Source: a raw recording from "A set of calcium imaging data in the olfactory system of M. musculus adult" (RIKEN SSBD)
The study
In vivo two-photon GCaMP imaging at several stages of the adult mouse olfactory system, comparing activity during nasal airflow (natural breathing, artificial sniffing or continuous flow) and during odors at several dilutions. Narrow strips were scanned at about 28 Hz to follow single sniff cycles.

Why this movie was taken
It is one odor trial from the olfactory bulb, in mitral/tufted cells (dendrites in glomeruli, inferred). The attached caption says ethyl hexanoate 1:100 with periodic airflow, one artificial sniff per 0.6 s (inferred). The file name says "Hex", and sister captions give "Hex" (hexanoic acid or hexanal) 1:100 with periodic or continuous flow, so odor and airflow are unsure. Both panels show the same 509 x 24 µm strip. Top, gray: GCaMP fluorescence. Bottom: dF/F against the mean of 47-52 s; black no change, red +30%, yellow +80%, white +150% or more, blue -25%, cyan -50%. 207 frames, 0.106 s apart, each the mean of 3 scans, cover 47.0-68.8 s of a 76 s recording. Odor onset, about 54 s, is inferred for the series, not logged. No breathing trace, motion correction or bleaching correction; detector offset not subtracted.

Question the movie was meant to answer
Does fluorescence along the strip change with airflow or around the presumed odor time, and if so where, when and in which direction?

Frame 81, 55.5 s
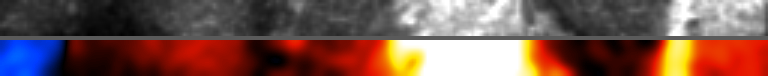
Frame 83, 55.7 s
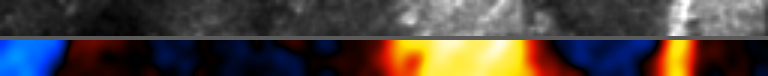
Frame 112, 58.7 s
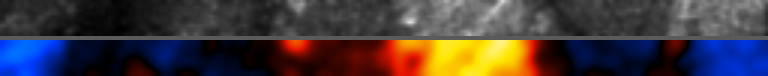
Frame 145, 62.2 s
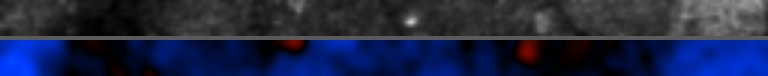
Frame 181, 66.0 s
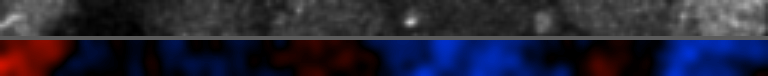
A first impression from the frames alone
A neighbouring glomerulus becomes more active as the odor response ends, like a rebound or off-response. Frames: this bowl-shaped region swings low early in the odor response (55.0, 55.7 and 58.1 s), is slightly raised at 59.4–60.7 s, and stands out with a clear outline at 61.3, 61.9, 62.6, 63.2 and 63.7 s. There it crests about 15%, locally 25%, above its mean, against about 10% before odor. It has faded by about 65 s. Meanwhile the strong lobe beside it falls to or below its mean. Inference: release from inhibition, a true off-response of its sensory input, or residual odor at low concentration reaching a sensitive receptor. The rise seems to begin before the lobe collapses, so release from that lobe cannot be the only cause.

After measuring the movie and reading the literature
One scent unit stays brighter after odor ends
In one mouse olfactory bulb strip, a single patch that an odor hardly excited became brighter for about three seconds after that odor stopped (1 of 1 trial), and after a second odor that excited it strongly it first dimmed below its resting level for about a second and then brightened again (4 of 4 trials).

The rounded neuropil between the strong lobe and the bright tuft does become more active after the odor ends: 1 of 1 ethyl hexanoate trial, and 4 of 4 trials with the other odor in the same strip. What causes it is untested, because there is no odor trace, no varied odor duration, no blank trial and no record of sensory input.

The region pulses with each artificial sniff (0.598 s), so single frames can mislead. Cycle means were 0.003±0.008 before odor and 0.094, 0.059, 0.068, 0.051 and 0.044 in the five cycles after it, back near baseline by 64 s. With the airflow cycle removed, the residual was +0.076 then +0.054, against a baseline maximum of 0.013. Crest and trough rise together while pulse size and phase return to pre-odor values: a mostly tonic lift. It fills the bowl while tissue on both sides falls. Averaging three scans per frame, a 4 µm blur and a fixed strip cannot make a three-second rise confined to a much larger region; offset subtraction changes only its size. Landmarks hardly move, though focus was not measured independently.

Two details of the first reading fail. Only the first sniff crest is missing early in the odor, and the largest crest of the movie soon follows. And the off-rise does not start before the lobe collapses: a small flat elevation, perhaps glare, is followed by a step in that very cycle. Release from the lobe therefore stays possible here.

After the other odor the form differs. The region, strongly excited on each pulse, falls to -0.10 to -0.24 and then rises to +0.19 to +0.38. In both periodic-flow trials its sniff pulses nearly vanish in the gap while the tuft keeps pulsing. Simple washout of odor would not give a dip and then a rise, and the lobe is too weak late in these trials to be a convincing brake. In the later-starting trial dip and rise also come later, but onset and offset move together, so a delayed onset response is not separated.

Against a single rebound mechanism: the main trial has no dip, is small and is unreplicated, and the Hex trials keep a slow tail of 0.08-0.125. I put rebound or off-response at about 55% and lingering odor at about 22%. The nearest paper opened describes offset responses in juxtaglomerular cells (PMC3578271); rebound in tufted cells is anticipated in PMC8127944. What is left as new is the odor-dependent form in one neuropil region. The likely source paper could not be opened.

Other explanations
1. Residual odor at a sensitive receptor (about 22%). For: about 3 s of persistence, no dip in the main trial, slow tails in Hex, no odor record. Against: in 4 of 4 Hex trials the region dips before rising, which simple washout does not give, although a non-monotonic dose response could; in the main trial pulse phase is advanced about 25 degrees in odor but is back to its pre-odor value during the off-rise.
2. Release from inhibition by the strong lobe as sole cause in the main trial (about 15%). For: the step coincides with lobe collapse, so the reader's argument against it fails. Against: in Hex the lobe is weak late in the odor and the region rises 0.75-1.5 s after offset.
3. Delayed response to odor onset rather than to offset: not excluded, since odor duration never varies (about 5%).
4. Sampling of airflow phase: rejected.
5. Lobe glare: wrong sign for the off-rise; possible for the small elevation during odor.
6. Movement, focus, bleaching, processing: under 3%.

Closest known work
Nearest, PMC3578271 (opened, passages read): juxtaglomerular neurons in mouse bulb with calcium rises at odor offset, checked with three odor durations. Same: off-rise of calcium in the glomerular layer in vivo. Differs: cell bodies with bulk dyes, not neuropil; has the duration test missing here. Left as new: neuropil of one region giving a lift after one odor and dip-then-rise after another.
PMC8059884 (opened, passages read): glutamate and calcium on mitral/tufted dendrites, with suppressive, biphasic and slowly decaying signals; suppression nearly always mirrored in glutamate. Differs: no rebound in passages read.
PMC8127944 (opened, passages read): glomerular mitral/tufted imaging; keeps 1 s after the plume because inhibition can induce tufted-cell rebound (cites Cavarretta 2018). Differs: rebound not measured in passages read.
PMC7073388 (opened, passages read): decay after odor off in paired glomeruli; no off-rise in passages read.
PMC7335155 (opened, passages read): antagonism in sensory neurons; no offset response in passages read.
PMC11908152, PMC6597857, PMC8275716 (opened by keyword only): no match for offset or rebound terms.
Patterson 2013 (cited in PMC8059884), post-odor 'afterimage': from memory, not found or opened.

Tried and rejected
Phase aliasing of displayed frames. Movement or focus; repeated frames. Bleaching or global drift (neighbours negative). Lobe glare (wrong sign after offset). Reader's claim of a rise before the lobe falls, and of early suppression beyond the first cycle. Uniqueness in the strip: not claimed, because x 256 (small bright cell area) also stays above baseline in 4 of 4 Hex trials, as a remnant of its odor response, and x 32 recovers late in the main movie. An automatic dip/peak search failed in the main movie because there is no dip. Ten searches found no report of this case.

